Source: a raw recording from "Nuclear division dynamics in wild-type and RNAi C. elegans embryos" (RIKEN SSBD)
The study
A collection of 3D time-lapse recordings of early C. elegans embryos, either wild type (N2) or with one gene silenced by RNAi, made to measure nuclear division dynamics. The record lists four R08D7.1 RNAi recordings and four wild-type ones.

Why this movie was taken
It is one of the R08D7.1 RNAi recordings, and was not chosen for what it shows; it may be uneventful. The record does not say what the gene does or how well it was silenced. Imaging is label-free DIC, so grey levels are optical contrast, not a marker. The six panels are six focal planes of the same embryo, 3.5 µm apart, in reading order; a nucleus can pass from one panel to the next. Scale 0.158 µm per pixel. There are 180 frames, 40 s apart, from 0 to 119.3 min; time since fertilisation is not recorded. Anterior is not marked. Each frame was shrunk and divided by its median brightness, so overall brightness changes over time cannot be interpreted. Sixteen frames are missing and appear black; this is not biology.

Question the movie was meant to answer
When and where do nuclei divide in this embryo after R08D7.1 RNAi, and do the timing and arrangement of divisions differ from wild type?

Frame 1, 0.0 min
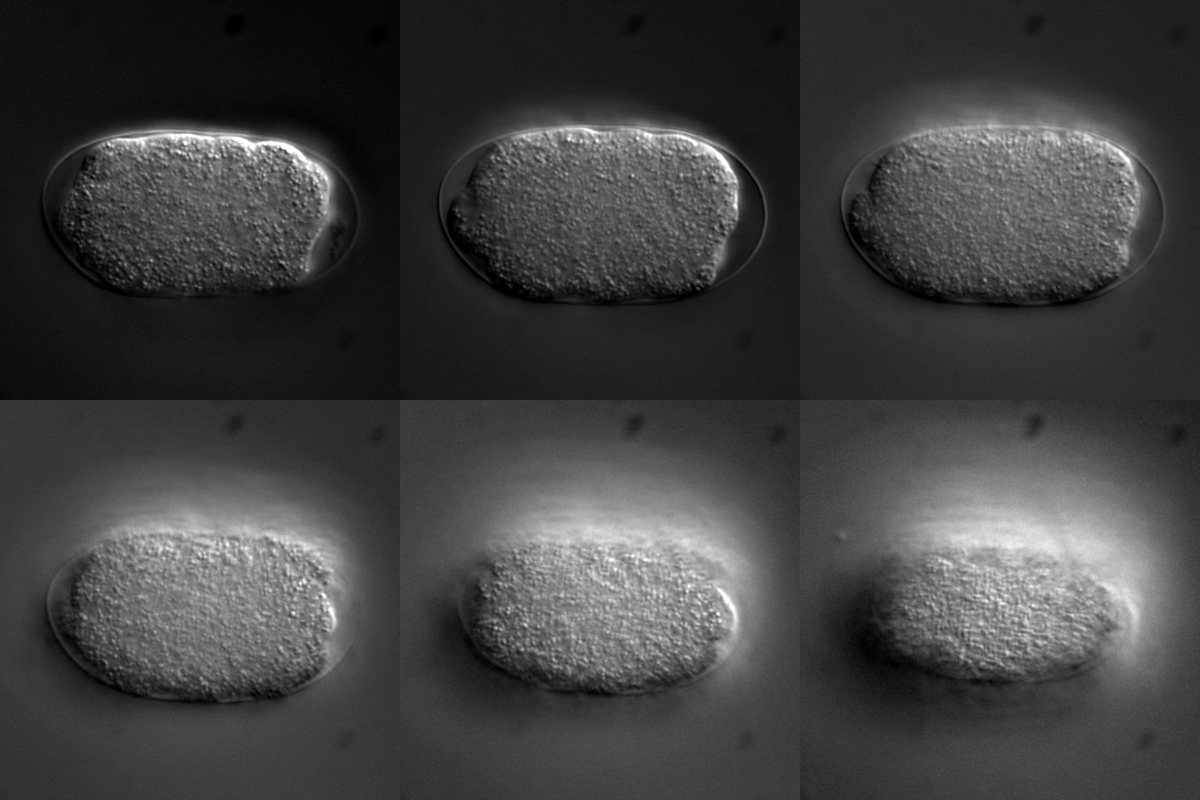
This is a one-cell C. elegans embryo inside its eggshell, a single large cytoplasm packed with yolk granules and other organelles that give the rough DIC texture. Nuclei exclude these granules, so they normally appear as smooth discs, and that exclusion is what lets divisions be followed without a label.

In wild type, after fertilisation the egg nucleus finishes meiosis, and the sperm's centrosomes set the posterior pole. Actomyosin contraction then ruffles the cortex and flows anteriorly, helping to sort the PAR proteins. The pronuclei meet, and an off-centre spindle cuts the zygote into a larger AB and a smaller P1, which later divide asynchronously. The experiment asks whether silencing R08D7.1 alters that timing or arrangement; its function is not given here.

At present the zygote is undivided, with no furrow and no convincing pronucleus in any of the six planes. It is therefore probably before pronuclei have swollen enough to see, in late meiosis or just after, though a small nucleus could lie between or outside these planes. The cell surface is scalloped and drawn back from the shell at both ends, consistent with cortical contractility, although one still frame cannot show movement. Neither polarity nor an RNAi effect can be judged yet.

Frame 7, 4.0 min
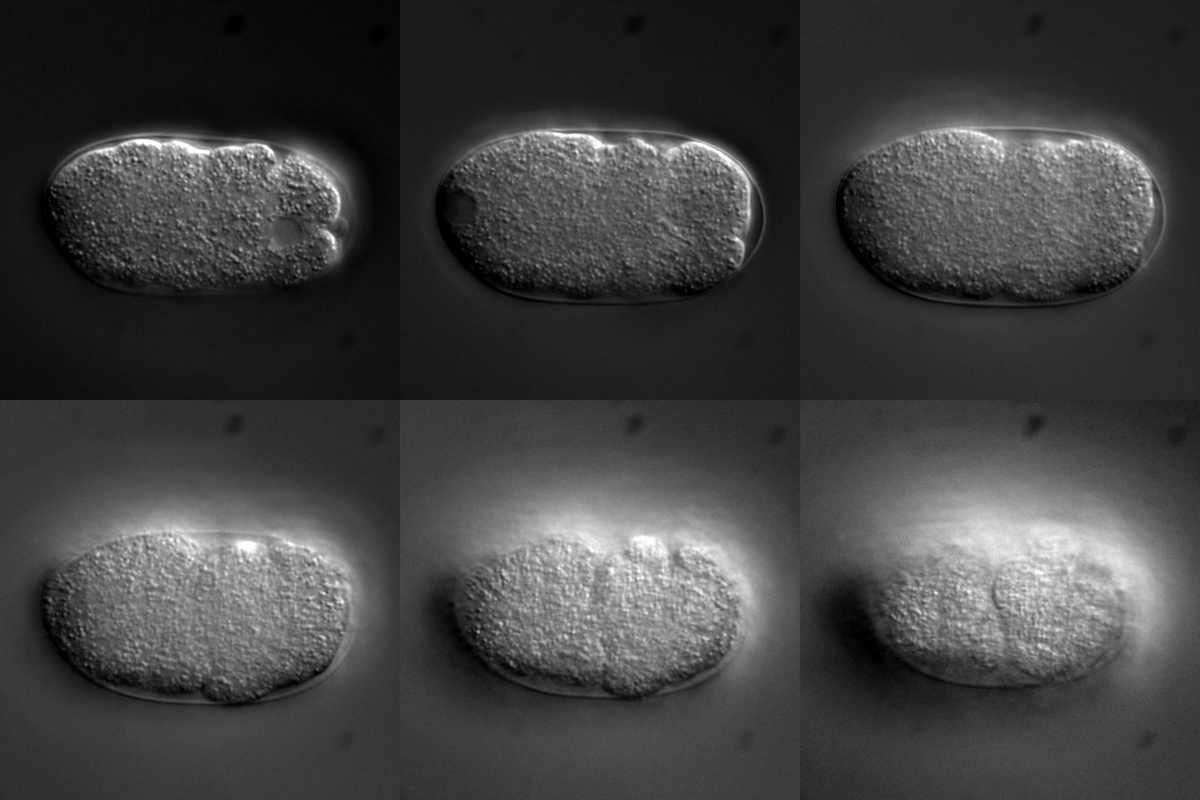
The zygote is breaking symmetry while its two pronuclei form. A granule-free patch appears beneath one pole by about 2.7 min and is a clear disc by 4.0 min, next to a cortical notch and a small body in the space under the shell, probably a polar body. That makes it probably the oocyte pronucleus and this pole anterior. A second disc at the opposite pole is then probably the sperm pronucleus, marking posterior. Meiosis has therefore probably just finished, and both nuclei are swelling as they import material.

The cortex supports this axis: the presumed posterior end has become smooth and rounded out against the shell, while folds persist over the middle and anterior. In wild type, sperm centrosomes locally reduce actomyosin contractility, and the cortex flows anteriorly. Mid-embryo indentations deepen at the boundary, probably an early pseudocleavage furrow rather than cytokinesis, since the pronuclei are still far apart. The sequence looks normal so far, without a wild-type timing comparison.

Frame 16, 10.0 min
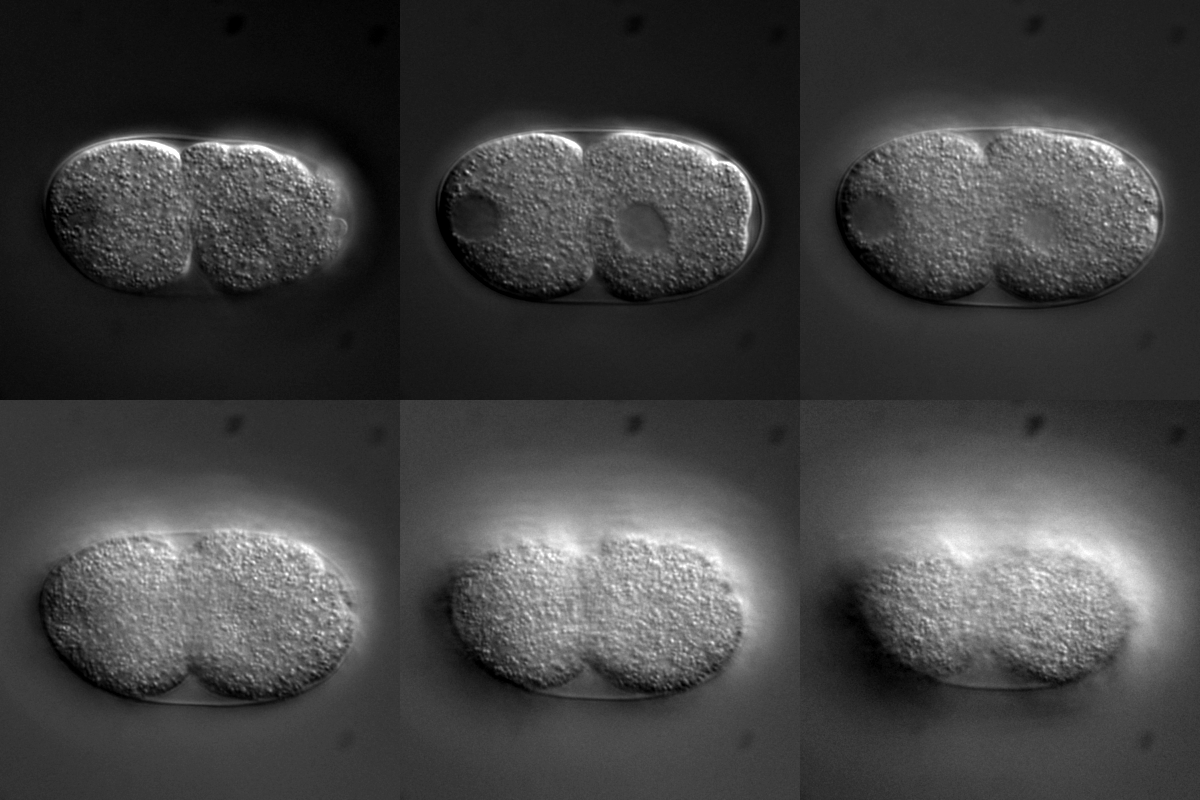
The zygote is now in pseudocleavage, and the oocyte pronucleus has begun migrating toward the sperm pronucleus. Scattered cortical folds gave way to one dominant constriction that deepened between about 8 and 10 min and indents the cell in every plane. Cytoplasm remains continuous through the middle and the pronuclei are still separate, so this is not cytokinesis. In wild type, contractile actomyosin accumulates anteriorly, and this furrow forms near its boundary with the relaxed posterior.

Both pronuclei have enlarged, probably through continued nuclear import. The oocyte pronucleus crept inward until about 8 min, then moved faster and deeper, but it is still anterior to the furrow. The sperm pronucleus stays near the posterior cortex. Slow movement followed by acceleration would fit cytoplasmic flow followed by dynein-driven transport along sperm-aster microtubules, though neither is visible here.

A small body persisting at the opposite pole strengthens the polar body and anterior assignments. No departure from the normal sequence is evident.

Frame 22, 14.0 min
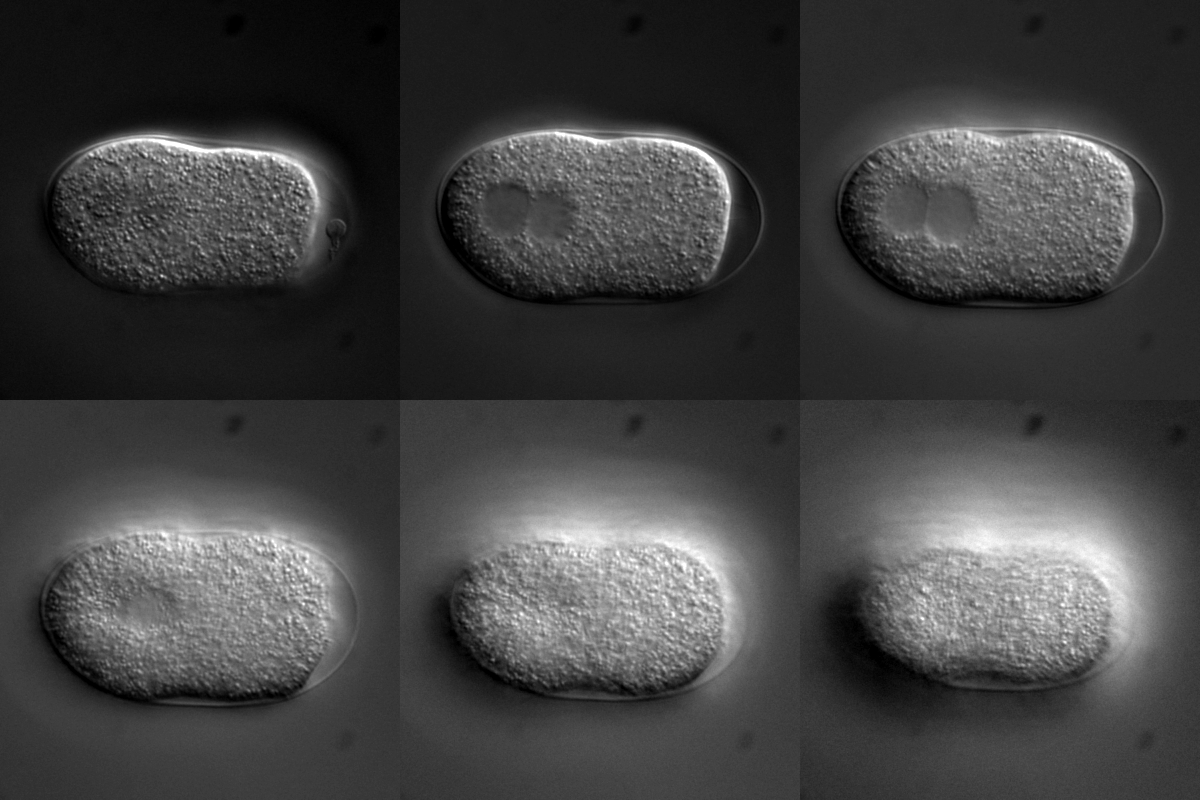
The two pronuclei have met near the posterior pole, and pseudocleavage has ended. The oocyte pronucleus made its fast run between 10.7 and 12.0 min, crossing the furrow region as the constriction relaxed. The sperm pronucleus moved off the posterior cortex, and the two touched by about 12.7 min. In wild type, dynein draws the oocyte pronucleus along sperm-aster microtubules, and the late acceleration fits that mechanism.

By 14.0 min the pair has a flattened shared boundary and has shifted slightly inward, probably the start of centration, in which the centrosomes and pronuclei move toward the cell centre and the future spindle axis is set. Both outlines remain distinct, so the genomes are still separate and mitosis has not visibly begun.

The furrow peaked near 10.7 min and is now a shallow dent, consistent with falling cortical contractility. The anterior surface has smoothed and withdrawn from the shell, leaving the presumed polar body in the gap. Meeting at the posterior is the normal arrangement, so no RNAi defect is apparent.

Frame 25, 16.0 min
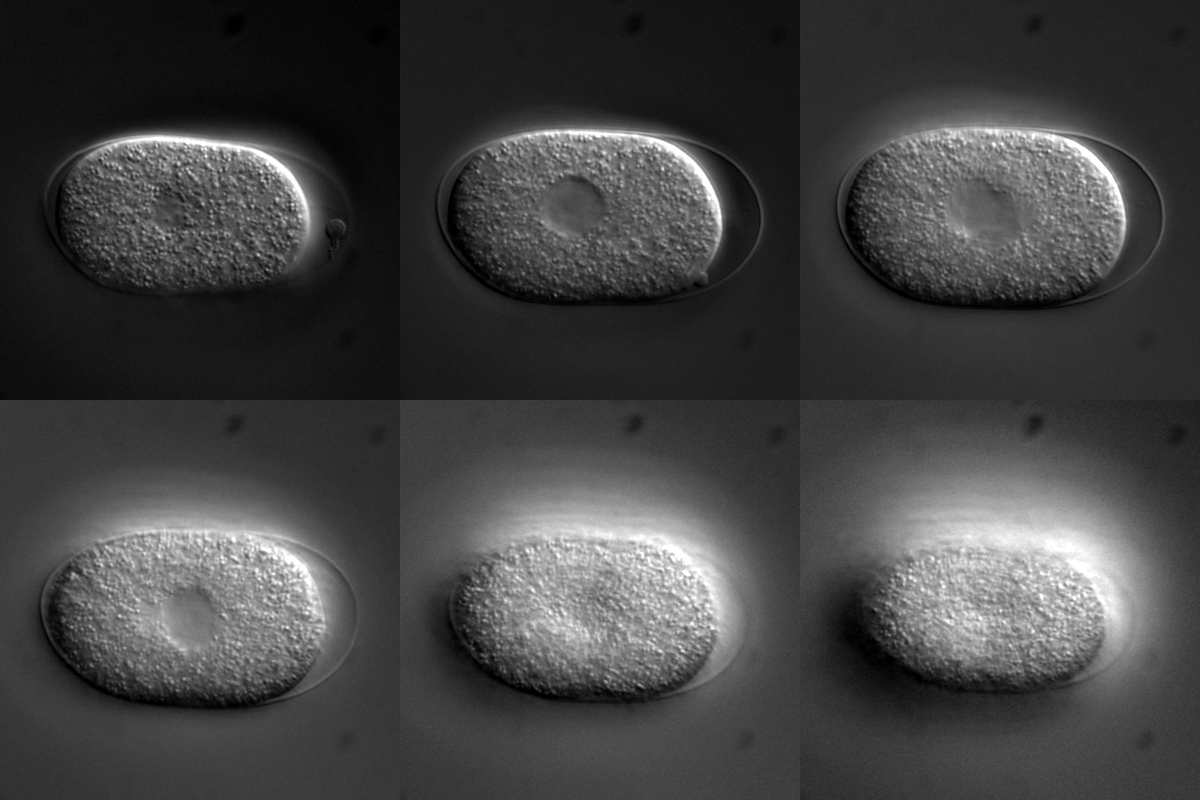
The paired pronuclei have centred and turned, probably setting up the first spindle along the long axis. Between 14.0 and 16.0 min the pair travelled roughly 8 µm anteriorly, reaching the middle of the cell. At first the pronuclei lay one behind the other, but by 15.3 min they overlapped, and now they sit mostly at different depths, one clearest in the second plane and the other in the fourth. They are therefore turning in depth, not fusing into one nucleus.

In wild type, the centrosomes lie in the groove between the pronuclei, and dynein pulling on their microtubules centres and rotates the complex. Radial alignment of granules just posterior to the pair at 15.3 min is probably one aster, which fits this. Both nuclear outlines persist, so envelope breakdown is not yet evident.

Pseudocleavage has fully resolved: the cell is a smooth oval, slightly withdrawn from the shell at both ends. A small body now visible at the anterior cortex may be the second polar body. Centration and rotation look normal.

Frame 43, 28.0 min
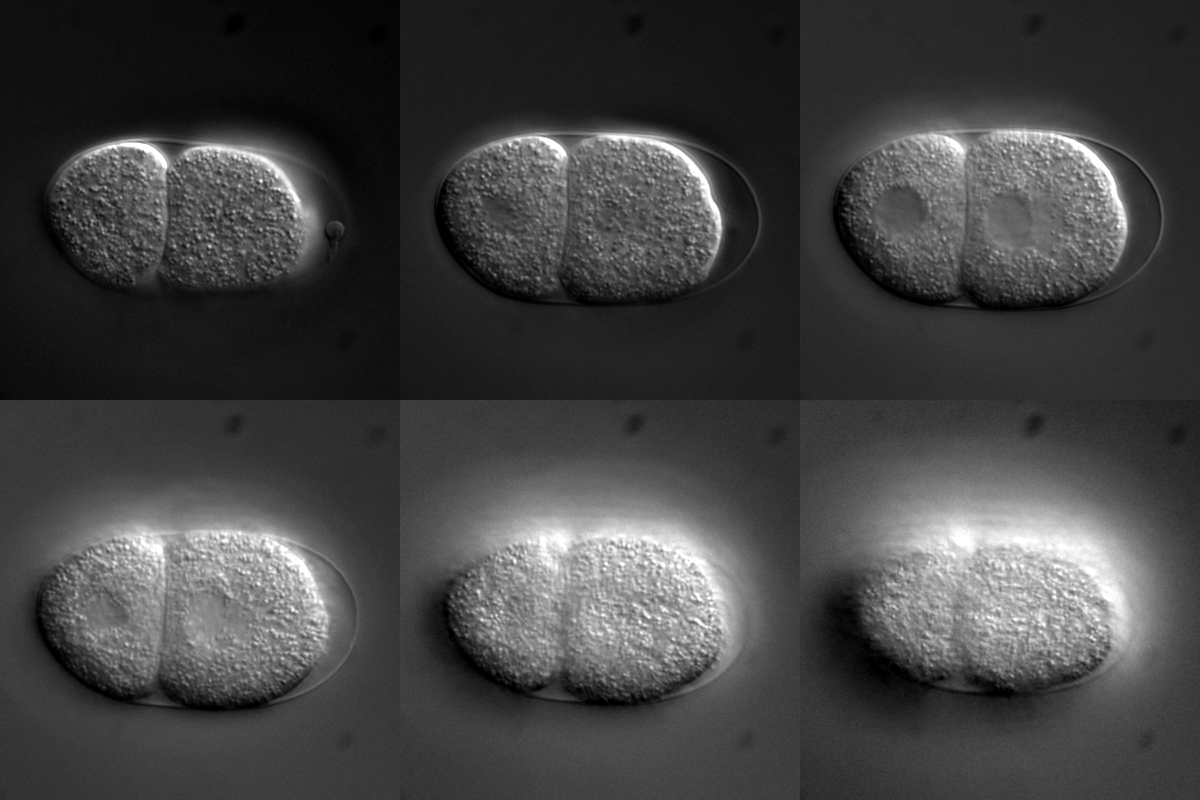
The zygote has completed its first mitosis and cut itself unequally into AB and P1, both now in interphase. A pronuclear disc is still faintly visible at 18.0 min, but from 18.7 min an elongated granule-free zone along the long axis replaces it. The envelopes therefore probably broke down in between, with the spindle lying lengthwise, as the earlier rotation predicted.

By 21.3 to 22.0 min the clear zone has stretched toward both poles, as in anaphase, while the furrow cuts in mainly from one side. The cleavage boundary spans the cell by 24.0 min. In wild type, stronger cortical pulling on posterior microtubules displaces the spindle, and the furrow follows its midzone. The same forces would explain the division here: AB, on the polar body side, takes about 56% of the length, supporting the anterior assignment.

Smooth nuclei reform by 26.0 min and are distinct discs, one per cell, at 28.0 min. The asymmetry looks normal; the next test is whether AB divides before P1.

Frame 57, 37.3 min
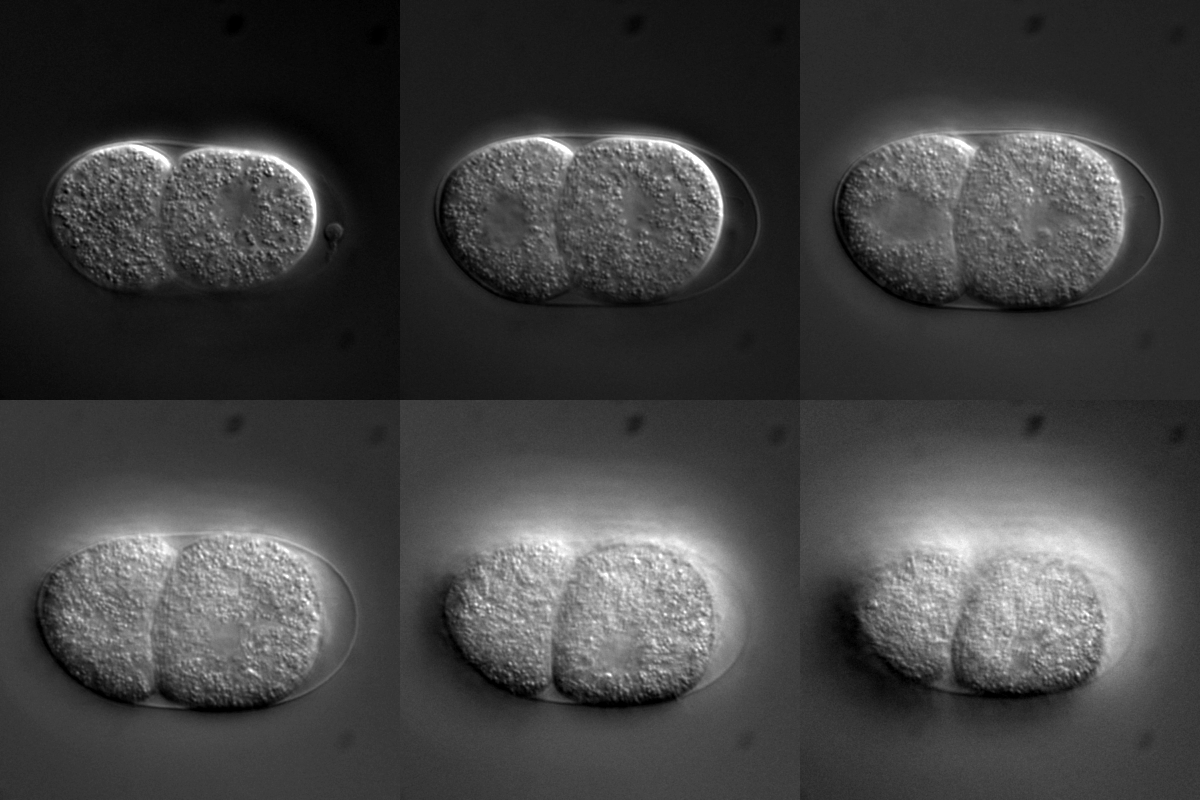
AB has entered mitosis ahead of P1, the normal order. The AB nucleus enlarged and stayed a clear disc through 34.0 min. By 36.0 min an irregular clear zone replaces it, so its envelope probably broke down in between, while P1 still had a rounded nucleus. In wild type, AB's larger size and its PAR-dependent bias in cell-cycle regulators make it divide first.

At 37.3 min AB has two granule-free zones, one in the shallowest plane and one in the fifth, so they lie about 14 µm apart in depth and are also offset sideways. This is probably anaphase, with the spindle steeply tilted across the embryo's long axis, as expected for AB. The radial granules around a small clear spot in the deep planes beforehand were probably one aster. No AB furrow is visible yet.

AB has rounded and bulges into P1, probably because its mitotic cortex is stiffer. P1's nuclear outline is now blurred, so its envelope may be starting to break down.

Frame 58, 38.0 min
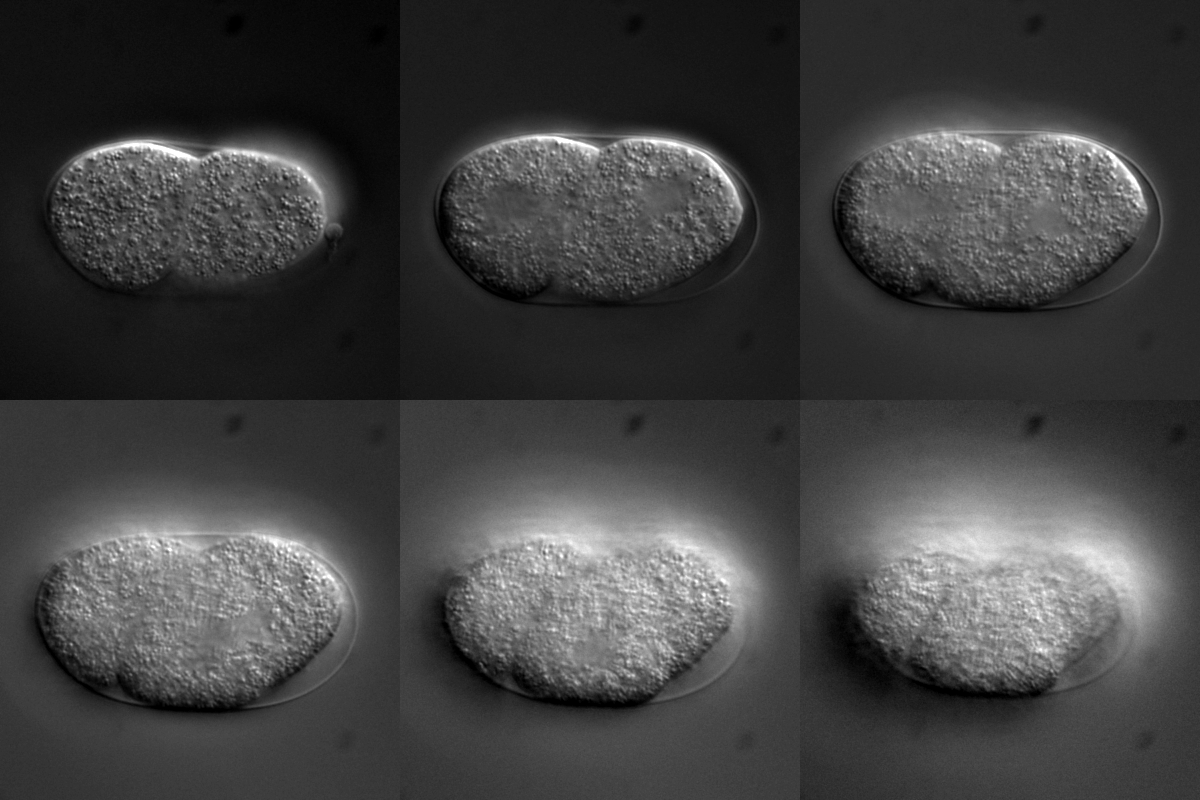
AB is elongating and skewing within the shell as its anaphase spindle lengthens. In 40 s one end of AB has pushed into the gap at the anterior pole, while the other has slid along the opposite side of the embryo toward P1. The two ends of the AB–P1 contact have shifted in opposite directions, so the boundary is now oblique and hard to trace across the middle planes. AB's anterior clear zone has moved forward and is now best seen in the second plane, with the other still near the fifth; the spindle has therefore tilted toward the long axis.

In wild type, the confining shell and cortical flows help skew AB this way, making ABa anterior and ABp dorsal. The same outcome is probable here. AB's flank between its two ends has flattened, perhaps the start of furrowing, but no clear furrow is visible.

P1 keeps a diffuse clear zone without a crisp nuclear outline, so it has probably entered mitosis shortly after AB, as normal.

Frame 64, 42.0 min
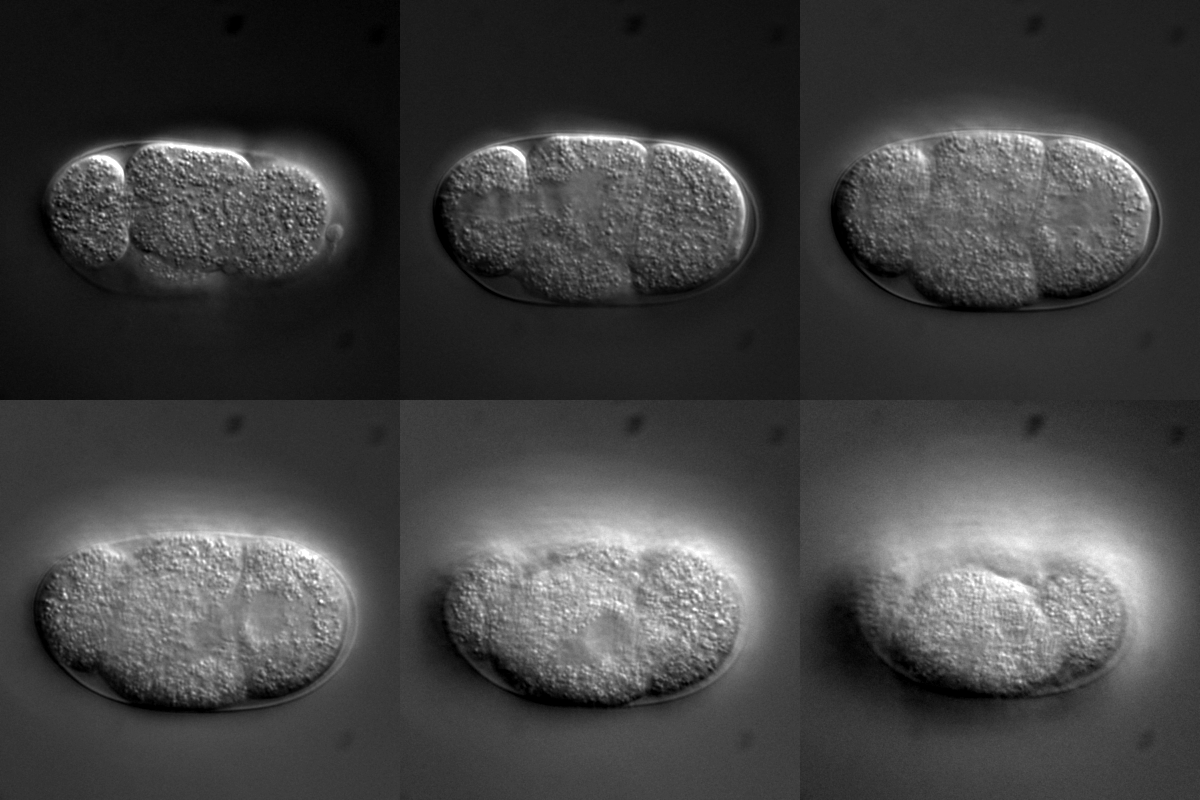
The embryo has reached the four-cell stage, with AB and then P1 dividing in the normal order. AB's furrow is evident by 38.7 min: ABa fills the anterior end, while ABp rounds up in the deep planes, off to one side of the midline. The dorsal side is therefore probably deep and toward that side.

P1's clear zone stretched along the long axis by 39.3 min, as in anaphase, about 2 min after AB's. P1 lengthened until it pressed against ABa in the shallow planes, and between 40.7 and 42.0 min it cleaved into a smaller posterior P2 and a larger EMS lying beneath ABp. In wild type, the P1 centrosomes rotate onto the long axis, and the spindle is displaced posteriorly, making P2 smaller.

ABa and ABp already have smooth interphase nuclei, whereas P2 and EMS still show irregular clear zones, so theirs are probably reforming. The rhomboid arrangement looks normal, with no apparent RNAi defect.

